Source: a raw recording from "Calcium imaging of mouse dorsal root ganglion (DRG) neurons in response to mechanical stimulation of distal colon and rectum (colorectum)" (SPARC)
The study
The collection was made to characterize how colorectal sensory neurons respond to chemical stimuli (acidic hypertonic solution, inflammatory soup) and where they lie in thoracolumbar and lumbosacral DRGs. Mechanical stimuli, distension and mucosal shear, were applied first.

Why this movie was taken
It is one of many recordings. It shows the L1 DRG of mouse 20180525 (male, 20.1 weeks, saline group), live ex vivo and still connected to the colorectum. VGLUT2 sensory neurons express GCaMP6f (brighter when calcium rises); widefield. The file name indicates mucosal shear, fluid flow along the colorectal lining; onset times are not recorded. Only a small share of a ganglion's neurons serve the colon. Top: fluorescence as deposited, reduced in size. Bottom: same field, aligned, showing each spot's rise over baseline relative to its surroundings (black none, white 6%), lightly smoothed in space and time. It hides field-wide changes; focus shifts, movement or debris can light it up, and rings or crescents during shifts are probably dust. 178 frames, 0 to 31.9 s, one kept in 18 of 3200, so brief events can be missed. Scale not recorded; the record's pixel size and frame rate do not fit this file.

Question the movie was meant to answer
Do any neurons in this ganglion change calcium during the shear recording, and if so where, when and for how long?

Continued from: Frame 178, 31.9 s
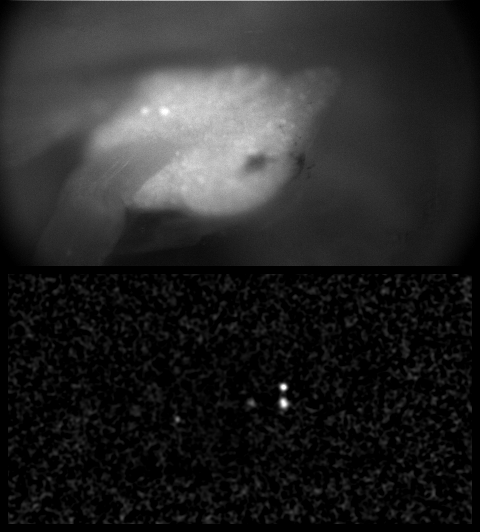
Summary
VGLUT2 sensory neurons in this L1 ganglion send one axon branch to peripheral organs and another to the spinal cord. From other work, few L1 neurons serve the mouse distal colon, whose sensory neurons lie mainly in L6 (PMC11263295). Spikes reaching the soma open voltage-gated calcium channels, GCaMP6f brightens, and pumps and buffers then clear the calcium.

Most of the ganglion stayed quiet. Two compact sites near the far margin, probably neighbouring somata, changed most. The one nearer the tapering end brightened in abrupt jumps, each largely complete within about 0.2 s, and faded with a time constant of about 0.8 to 1.4 s. A faint jump at 4.1 s was followed by a staircase from 6.1 s that peaked near 8.6 s at 10 to 11% and ended by about 11.5 s. Further episodes began at 12.2, 14.8, 15.7 and 18.2 s, with isolated transients at 21.2, 23.4 and 27.0 s and a last staircase from 28.8 s to the end. Its companion rose smoothly from about 12.6 s to some 10% near 21 s and then ebbed to about 8%, without jumps. Weaker sites came and went elsewhere, and one soma in the rounded lobe slowly dimmed throughout.

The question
Partly answered. Probably two neurons changed calcium, side by side in the far-margin strip between the dark patch and the tapering end. One did so in transients of about a second and in staircases of up to five seconds; the other for about nineteen seconds, its end unseen. The frames at 7.0, 15.3, 19.6 and 31.9 s show this: the first cell alone, both, the companion alone, then both. The dark specks beside them neither moved nor faded, and the tissue shifted far too little to produce such changes, so movement is unlikely. A weaker site where the axon bundle meets the lobe is probably a third neuron, since it also lights up in another recording.

Shear is not shown to be the cause. No flow onset is recorded. In another recording at the same depth, probably of distension, the intermittent site was at least as active, so its firing is not specific to flow. The companion was flat there, which makes it the better candidate for a shear response, but only a candidate.

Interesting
1. Adjacent cells gained calcium differently: one in steps, the other smoothly. In another colorectal preparation, GCaMP6f in DRG somata resolved single spikes up to about 4 Hz but not reliably at 8 Hz (PMC6513768). The first cell may therefore fire slowly and irregularly, and the companion fast, or take up calcium slowly without spikes. A third neuron in the rounded lobe showed a similar smooth, lasting rise in the probable distension recording, so such rises are not peculiar to shear. Confidence is high in the difference, low in its cause. Analyse all 3200 frames, record spikes from both cells, and block them with tetrodotoxin plus a blocker of resistant sodium channels.

2. The intermittent neuron may be spontaneously active, or sensitive to both distension and flow. From other work, some colorectal afferents respond to both (PMC6513768). Confidence that it is active in both recordings is moderate to high; the choice between the explanations is open. An unstimulated recording and repeated shear with a flow marker would decide, and retrograde tracing would show whether either cell serves the colorectum.

3. Two very bright cells changed by less than about 1%. They may be injured and calcium-loaded, or simply express much GCaMP6f; a bright baseline could also hide small rises. Confidence is high in their brightness, low in its meaning. Test with high potassium, a ratiometric calcium dye and ATF3 staining.

